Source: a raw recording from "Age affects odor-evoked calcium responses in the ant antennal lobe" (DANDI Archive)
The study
The authors image odour-evoked calcium signals in the antennal lobe of living clonal raider ants (Ooceraea biroi), asking whether odour coding differs between young, nurse-like ants (about two weeks) and older, forager-like ants (about two months). Ants received five general odorants, two alarm pheromones or paraffin oil solvent.

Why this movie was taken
It is one recording of many, from an 18-day-old worker (clonal line B; ie1-DsRed, ObirOrco-QF2, 15xQUAS-GCaMP6s) given 48% ethylpyrazine, a general odorant, triggered from 2.4 to 7.4 s. GCaMP6s reports calcium in Orco-positive olfactory sensory axons in glomeruli of the right antennal lobe (up lateral, right anterior). Two-photon; 40 volumes, 1.21 s apart, 0 to 47.18 s; 0.385 µm per pixel. Top row: mean of 4 planes 25-70 µm deep; bottom: mean of 4 planes 85-130 µm deep, with separate contrast. Left: fluorescence. Right: change from the mean of the first 3 volumes (dark grey none, brighter a rise, black a fall). Only 8 of 33 planes are used, so some glomeruli are missed. Planes were aligned in x and y only; depth shifts can cause flicker or mottling, and bleaching can cause slow dimming.

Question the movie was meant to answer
Does calcium change in the antennal lobe around the ethylpyrazine stimulus and, if so, where, when and for how long?

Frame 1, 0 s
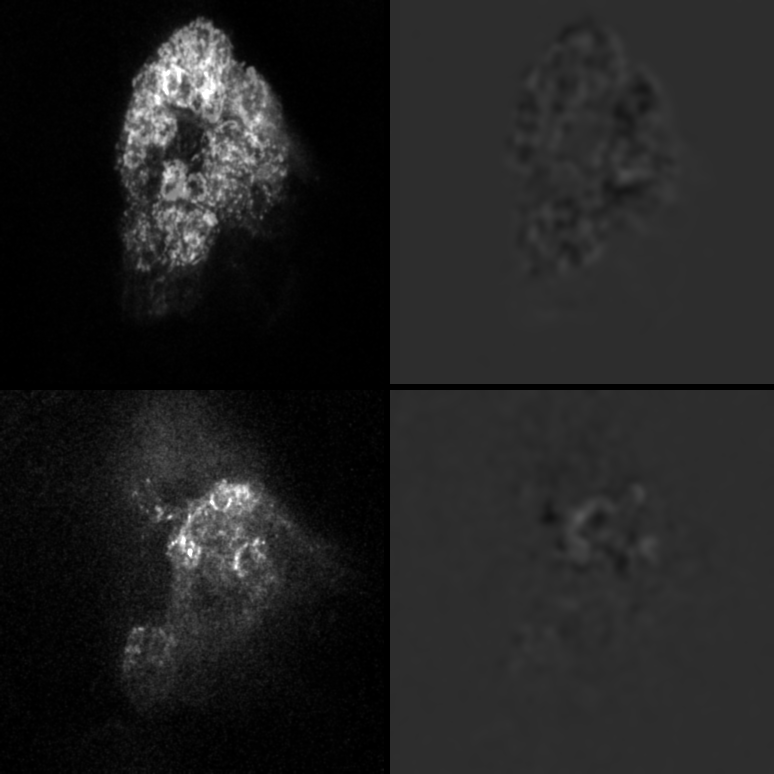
The antennal lobe is at rest, about 2.4 s before ethylpyrazine is triggered. It is the ant's first olfactory relay. Sensory neurons in the antenna send axons here, and in insects generally, axons sharing an odorant receptor converge on one or a few glomeruli, where they contact projection neurons and local interneurons. Odorant binding opens receptor-Orco cation channels; the resulting spikes let calcium into the axon terminals. Only Orco-positive axons carry GCaMP6s, so the signal reports sensory input, not the lobe's output.

In the shallow planes, glomeruli pack tightly, many with bright rims and dimmer centres, suggesting that terminals concentrate at the periphery. They surround a dark core, probably neuropil or tracts lacking labelled axons. Deeper, a lateral arc of brighter rims and a separate, fainter posterior-medial group remain visible. This resting brightness mixes axon density, reporter expression and basal calcium, so a bright glomerulus is not necessarily an active one.

The change map shows only weak, paired rises and falls along glomerular edges, more like slight tissue movement than whole glomeruli activating. The experiment asks which glomeruli the odorant recruits. A sparse subset would be expected if few receptors detect it, and a calcium response should fill a glomerulus coherently and then decay.

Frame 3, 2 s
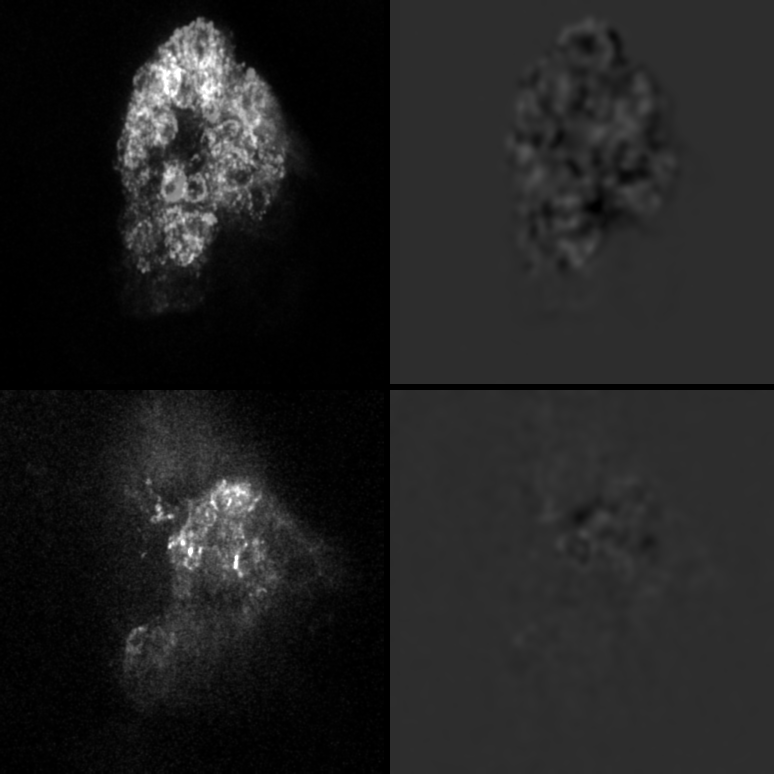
The antennal lobe shows no clear odour response yet. Ethylpyrazine is triggered only as this volume begins, and the odorant must still reach the antenna, bind receptors and drive spikes along the sensory axons.

In the shallow planes, patchy rises and falls strengthen across the lobe, but they alternate within and between neighbouring glomeruli instead of filling a few. In the deep planes a bright axonal crescent becomes a short bar, while the change map stays weak. Both fit tissue shifting in depth, probably from small movements of the living ant, better than calcium entry.

At 1 s one glomerulus-sized patch near the anterior-medial edge brightened diffusely, then fell below baseline. It precedes the trigger, so it cannot be evoked; it could be spontaneous terminal activity or movement. Since these three volumes form the baseline, its later darkness partly reflects that brighter moment and does not demonstrate inhibition.

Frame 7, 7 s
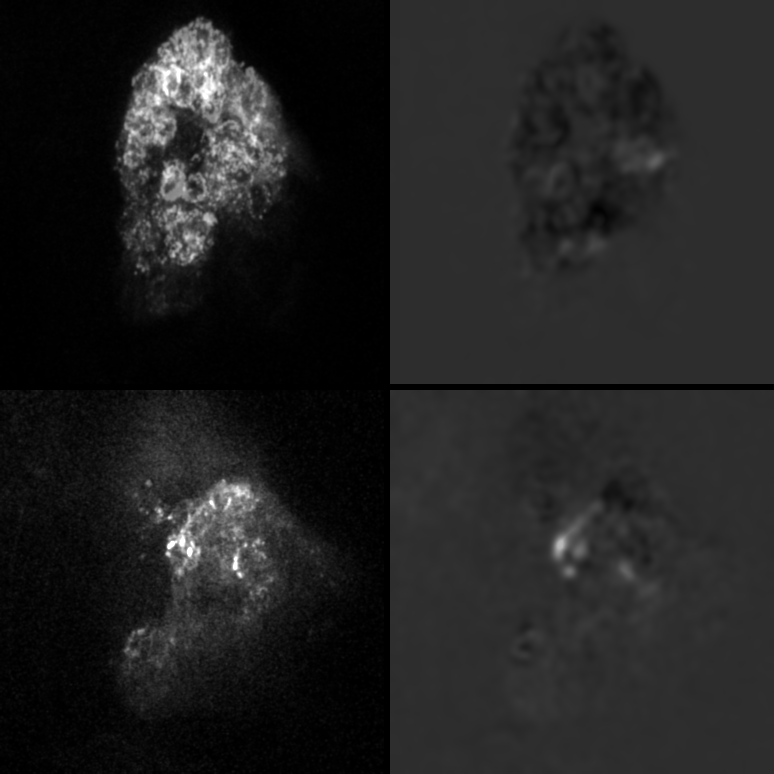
A localized calcium rise may be starting in the sensory terminals, but only at the end of this interval, nearly 5 s after the trigger. At 7 s a patch the size of one or two glomeruli brightens diffusely at the anterior edge of the shallow lobe, by about 9%, while most neighbours stay at or slightly below baseline. That is how a sparse receptor input should look, with spikes opening calcium channels across one glomerulus's terminals. Slow odorant delivery could explain the delay: in another young ant given ethylpyrazine, deep glomeruli also brighten clearly only from 7-8 s. One volume cannot exclude spontaneous activity or movement.

Deeper axons brighten earlier. From 4 s rises grow on the short bar and at the posterior end of the lateral arc, where they fill one grainy, glomerulus-sized patch at 5 s before narrowing to spots and, by 7 s, a line along the arc. Early odour input is possible, but tissue just lateral darkens with them, so a depth shift probably contributes.

The anterior-medial patch darkens further at 5 s, falling below even the first volume, while its medial flank brightens. An inflated baseline cannot explain that; paired changes like these suggest displaced tissue rather than inhibition.

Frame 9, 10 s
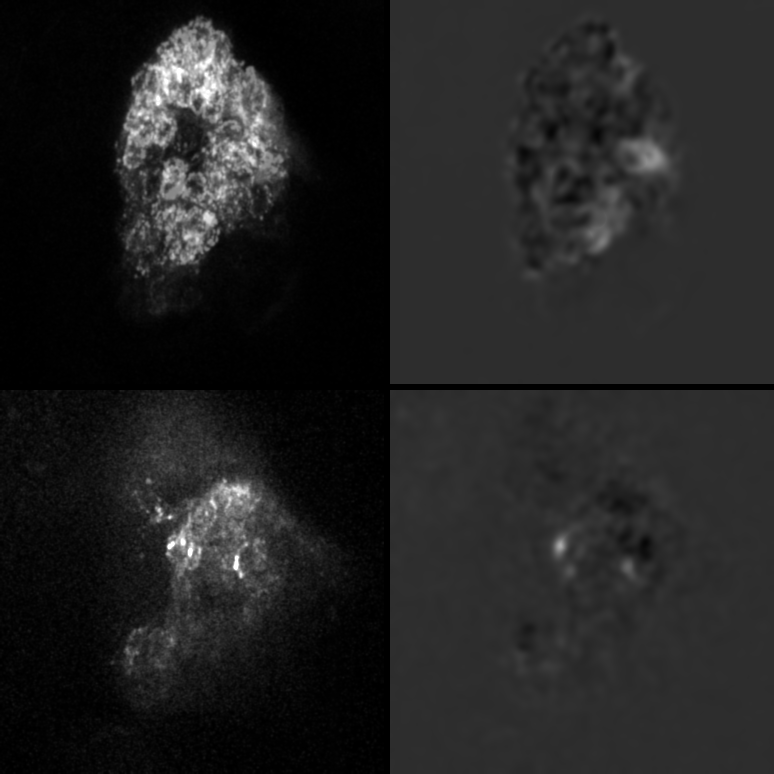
The sensory terminals at the anterior edge of the shallow lobe are probably responding to ethylpyrazine. The rise that began at 7 s reaches about 20% at 8 s and 35% at 10 s, a little over 2 s after the trigger ends. It stays in the same one or two glomeruli and now partly outlines a rim, where terminals seem concentrated. Lingering odorant, continued firing or slow calcium clearance and GCaMP6s decay could sustain it. The same place stays flat in this ant's ethanol and alarm-pheromone recordings, which argues against a movement that accompanies every trial.

A second region, anterior-medial, switches from below to above baseline by 8 s and stays up. It lies just medial to the patch that brightened before the trigger. A similar rise appears here at the same time when this ant is given ethanol, so it is not specific to ethylpyrazine and movement is the likelier cause. Mottling strengthens across the shallow lobe in the same volume.

Deeper, the line along the lateral arc fades by 10 s, leaving small spots beside a new dark patch, which favours movement over sustained calcium entry.

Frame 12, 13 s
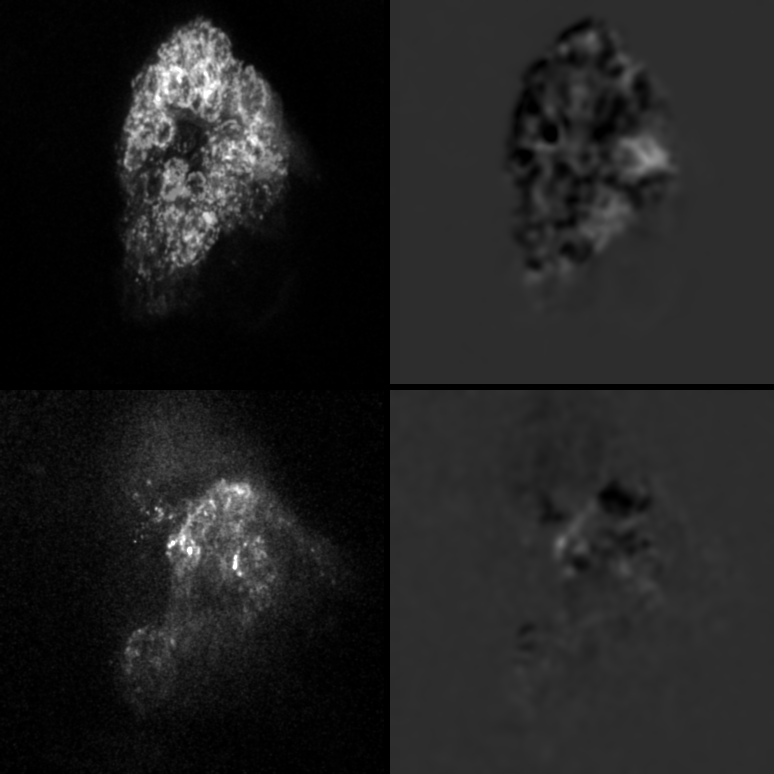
The sensory terminals at the anterior edge of the shallow lobe keep their raised calcium through 13 s, almost 6 s after the trigger ended, with no recovery: the rise holds at 30-36%. This now looks more like a real response than movement. At 11 s the mottling elsewhere in the shallow lobe nearly subsides, as if the tissue had returned close to its baseline depth, yet this one- or two-glomerulus rise persists. GCaMP6s usually decays within a few seconds of firing stopping, so lingering odorant or continued receptor-neuron firing probably helps sustain it.

A fainter glomerulus-sized patch appears near the posterior edge in that quiet 11 s volume, about 30% above baseline, and is reduced to thin streaks at 12-13 s. It could be late input, but its dependence on quiet tissue suggests depth. The anterior-medial rise is less stable. It shrinks to a small spot at 11 s, then returns fainter and broader as the mottling strengthens, so movement may explain much of it.

Deeper, a dark patch spreads near the lateral end of the arc while a thin line reappears along its posterior border. Paired changes like these suggest shifting tissue, not inhibited axons.

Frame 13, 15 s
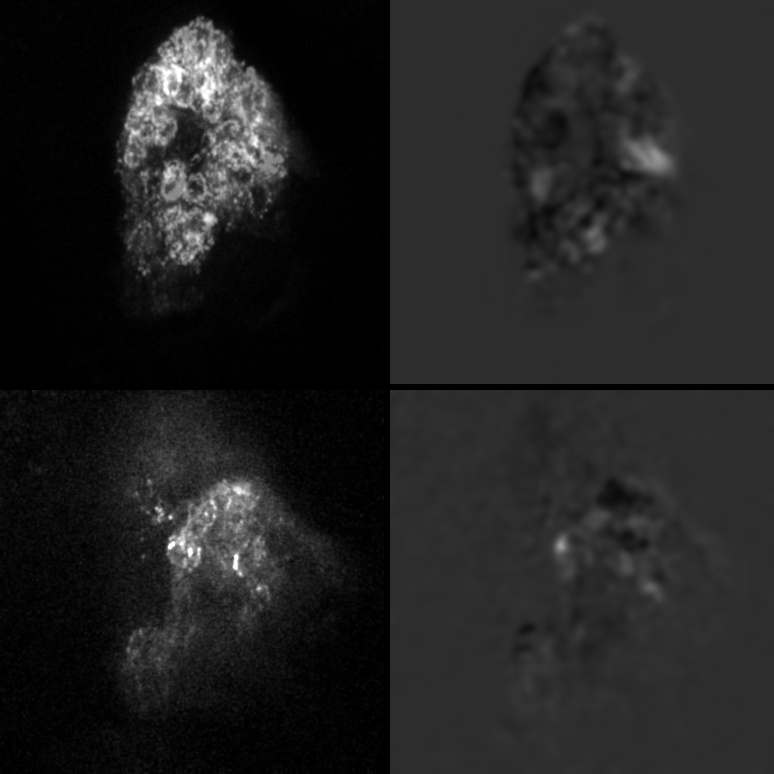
The sensory terminals at the anterior edge of the shallow lobe still hold raised calcium about 7 s after the trigger ended. As at 11 s, the surrounding mottling has subsided, yet this rise stays about as strong, which again favours evoked calcium over movement. It is now more compact, with a sharp medial border. In the raw fluorescence, terminals that differed at rest now converge on nearly one brightness, which hints at a detector ceiling, so the calcium peak may be understated and an early decline hidden. The absence of clear decay would otherwise suggest that odorant lingers at the antenna or that the receptor neurons keep firing.

The anterior-medial rise breaks into small spots as the mottling weakens, so it looks less like a second input. The fainter posterior patch of 11 s returns, as it did then, in a quiet volume. That could still be late input or spontaneous activity, but it fits a particular tissue depth.

Deeper, the line along the arc shrinks to a spot at its posterior end, and another spot appears anterior-medially. With dark patches persisting nearby, movement remains the likelier cause.

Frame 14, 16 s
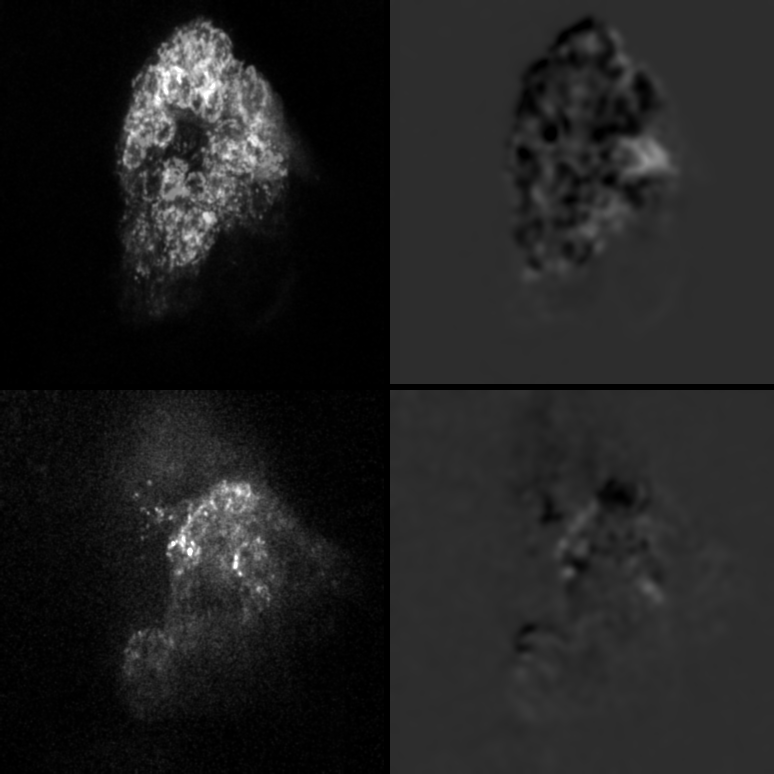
The sensory terminals at the anterior edge of the shallow lobe still hold raised calcium almost 9 s after the trigger ended, at about 35%, as at 13 s. Mottling returns strongly across the rest of the shallow lobe, so the tissue has probably shifted in depth again, yet this rise stays in place through both the quiet and the mottled volumes. Its streakier outline and slightly different shape probably come from that shift, so a small decay in calcium could not be judged here.

The posterior patch thins to streaks, as it did at 12-13 s. Twice it has filled out in a quiet volume and thinned when mottling returned, so it follows tissue depth more closely than the odour. The anterior-medial spots spread into a faint band along the lobe border as the mottling returns, again tracking movement.

Deeper, the bright spot at the posterior end of the arc breaks into thin lines and dots beside dark ones, which does not look like sustained calcium entry. The anterior-medial spot persists, but fainter.

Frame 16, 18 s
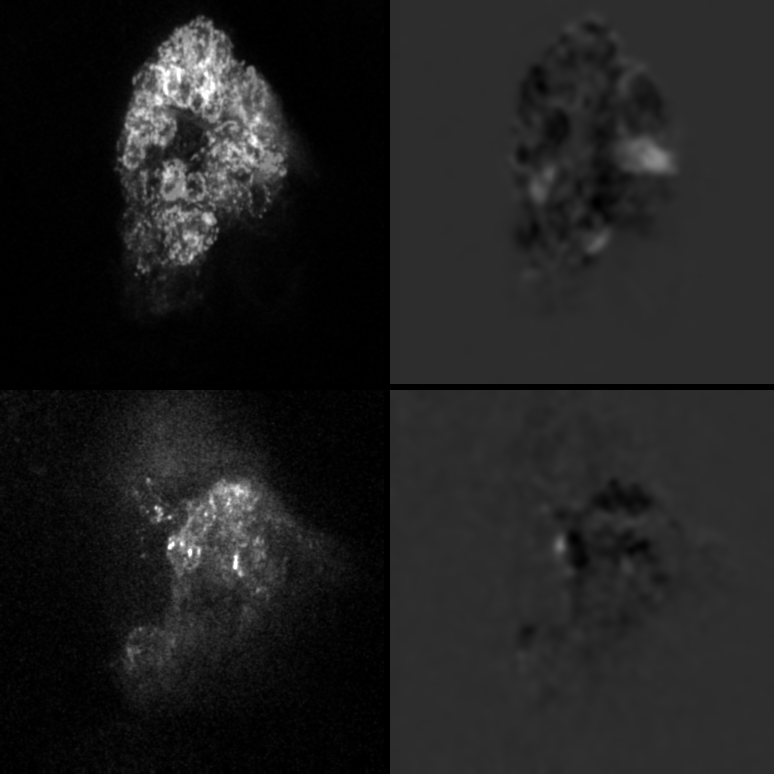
The sensory terminals at the anterior edge of the shallow lobe still hold raised calcium nearly 11 s after the trigger ended. As the mottling eases through 17 and 18 s, their rise becomes smoother again without clearly weakening relative to the rest of the lobe. This supports the idea that the streaks at 16 s came from tissue shift, and that lingering odorant or continued receptor-neuron firing maintains the calcium. In flies, too, receptor-neuron axons can stay raised after a sharply ended odour pulse (PMC5960692).

The patch near the posterior edge fills out again at 17 s and strengthens by 18 s. A weak, late input is possible, but because it shows best when the mottling is low, a particular tissue depth could also produce it. The anterior-medial band shrinks to one small spot, so it still tracks movement.

Deeper, the anterior-medial spot is lost by 18 s, while a bright spot at the posterior end of the arc sits against a dark strip, as displaced axons would. No convincing deep response is visible.

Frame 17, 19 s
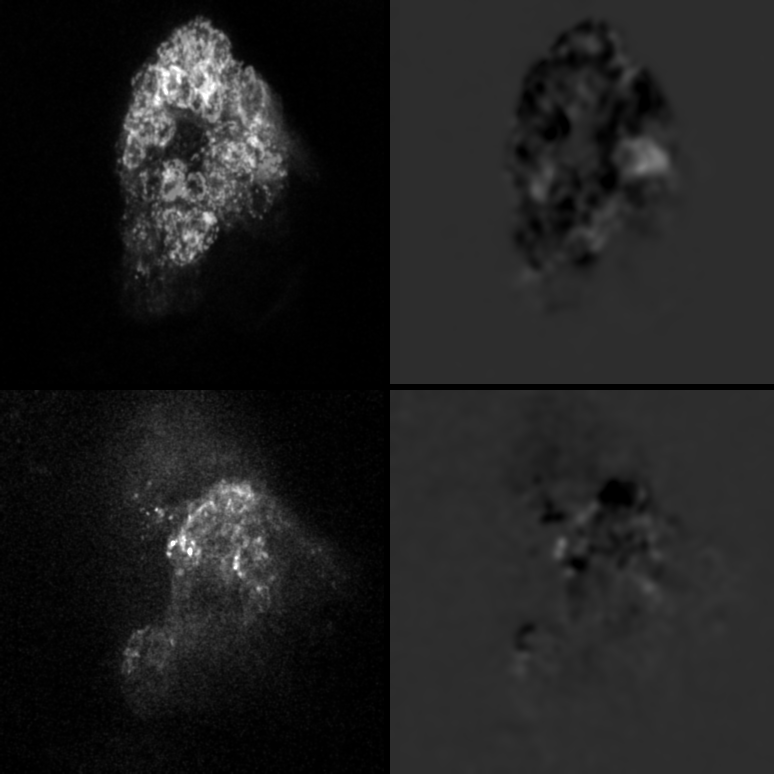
The sensory terminals at the anterior edge of the shallow lobe still hold raised calcium about 12 s after the trigger ended. Their rise looks slightly dimmer and blockier than at 18 s, but mottling has strengthened across the lobe, so this could be displaced tissue as easily as the start of recovery. Continued receptor-neuron firing, perhaps driven by lingering odorant, remains the likeliest support.

The posterior patch persists for a third volume, though fainter, and now survives stronger mottling. This slightly weakens the idea that it appears only when the tissue is quiet, but a late, weak input remains unproven. The anterior-medial spot again spreads into a faint band as mottling returns, as movement would predict.

Deeper, glomerular rims sharpen along the arc and in the posterior-medial group, while the arc's lateral end darkens further in the change map. Different axons have probably shifted into the imaged depth; this pattern is not evidence of inhibition.

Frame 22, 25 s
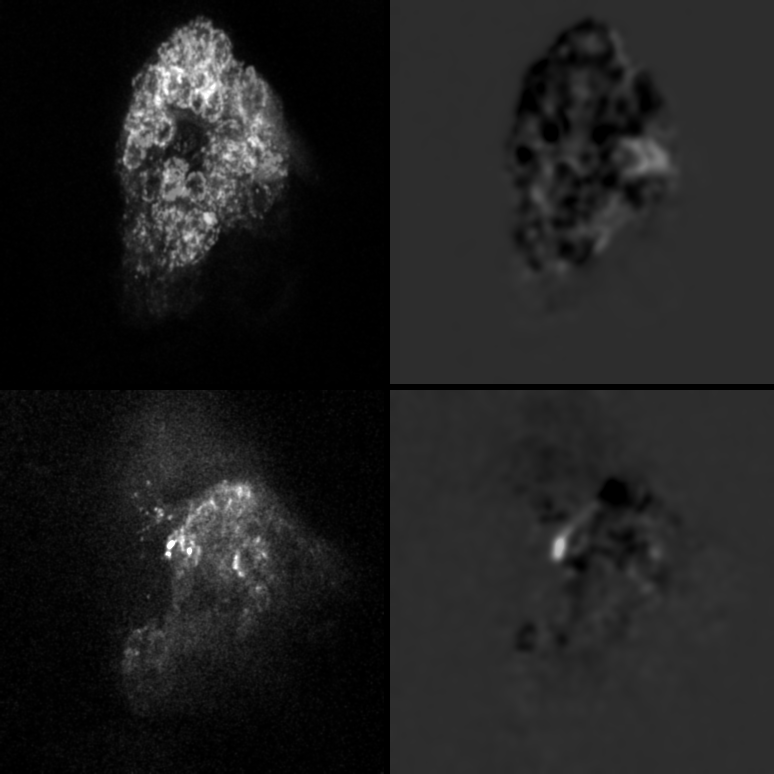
The sensory terminals at the anterior edge of the shallow lobe still hold raised calcium nearly 18 s after the trigger ended. Their rise turns streaky as mottling strengthens at 21-22 s, smooths in the quieter 24 s volume, and turns streaky again at 25 s. At about 28% it is slightly weaker than at 13 s, but the rest of the lobe has dimmed by a similar fraction, so this does not show decay. So long a plateau still fits lingering odorant with continued receptor-neuron firing, although slow drift in depth could now add to it.

Deeper, a spot at the posterior end of the lateral arc brightens from 21 s, peaks at 24 s and stays bright at 25 s. The same axons were as bright at 6 s, before the anterior terminals responded, so this is a return rather than a late recruitment. The line beside it fades at 24 s while the spot persists, so the two are not simply one flickering edge. The spot is smaller than a glomerulus, sits on bright axons and borders dark tissue, so displacement remains likelier than calcium entry.

The posterior shallow patch shows best at 24 s, again suggesting that it depends on depth.

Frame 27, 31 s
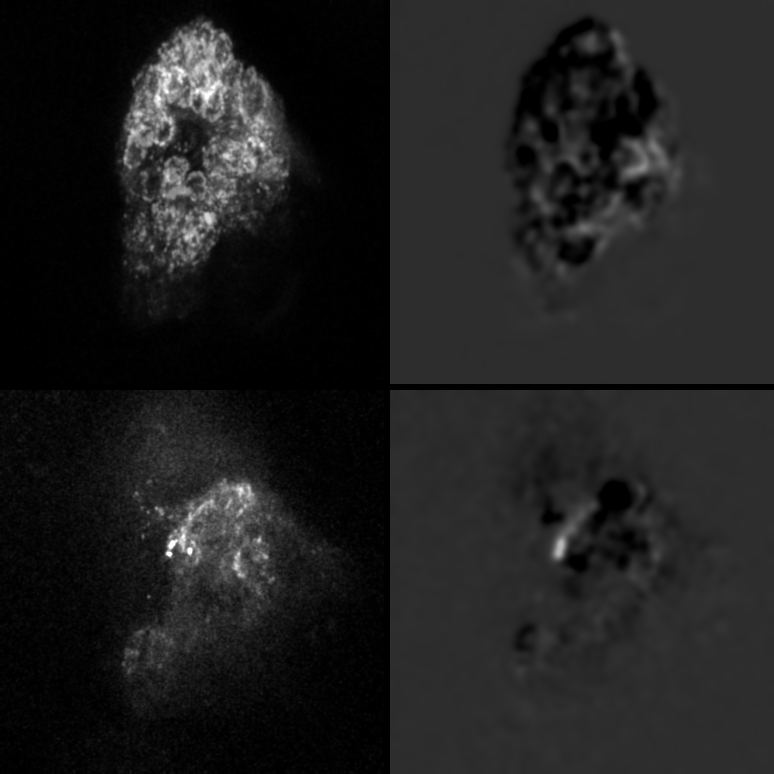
The sensory terminals at the anterior edge of the shallow lobe still hold raised calcium about 24 s after the trigger ended. Their rise is smooth and clear in the quieter 29 s volume, then breaks into streaks at 31 s as mottling strengthens, so tissue movement explains its changing texture better than calcium falling. The rise has shrunk to about 25%, from 36% at 13 s, but the surrounding lobe has dimmed by 11-15%, so relative to its neighbours it has barely weakened. Lingering odorant with continued receptor-neuron firing remains possible. A lasting offset in tissue depth may also be holding part of the signal up.

The anterior-medial band again spreads with the mottling, shrinks to a spot at 29 s and returns by 31 s, which argues further against a second input.

Deeper, the bright spot at the posterior end of the arc stretches into a line by 31 s beside enlarged dark patches, while the short bar of axons reverts to a rim-like outline. Different axons have probably moved into the imaged depth, weakening the case for late calcium entry there.

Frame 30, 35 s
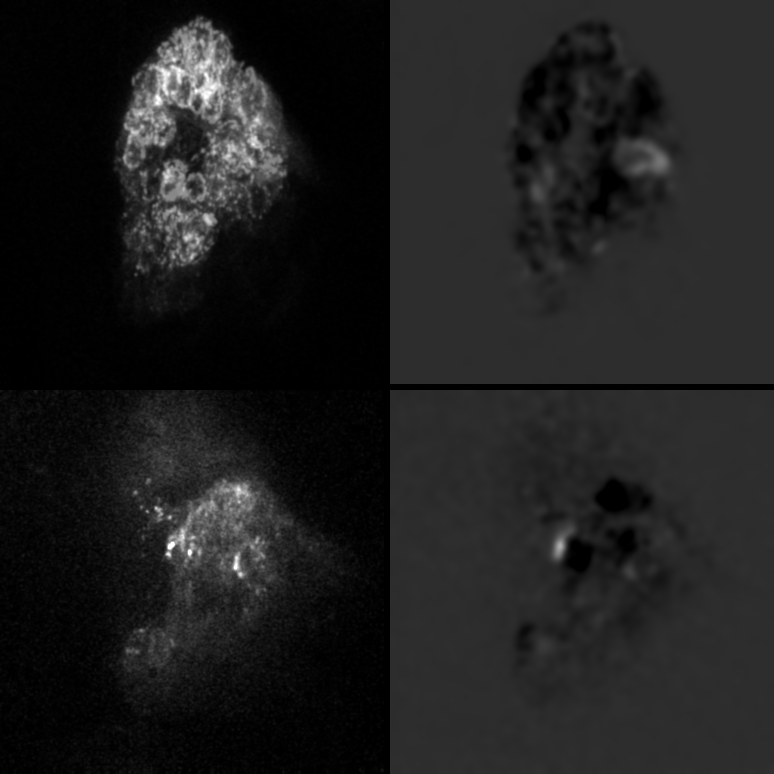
The sensory terminals at the anterior edge of the shallow lobe begin to lose calcium, though they are still raised about 28 s after the trigger ended. Their rise stays split into streaks through 34 s, then at 35 s merges into one smooth, compact patch, brightest along its anterior rim, as the surrounding mottling drops. It has fallen from about 25% at 31 s to 17%, faster than the rest of the lobe dims, so bleaching alone does not account for it. The same territory stays bright in both tissue states, which supports a real response. Its length is not exceptional: in another young ant given ethylpyrazine, a responding deep glomerulus also takes until about 35 s to return to baseline. Dark patches deeper show that the tissue has not fully regained its baseline depth, so displacement may still contribute.

The anterior-medial band again collapses to a small spot, and the faint posterior patch stands out again, both tracking the change in mottling. Much of the remaining shallow lobe sits below baseline, which bleaching explains more simply than widespread inhibition.

Deeper, the line along the arc shortens to a spot while the short axonal bar reappears, so different axons have probably moved into the imaged depth.

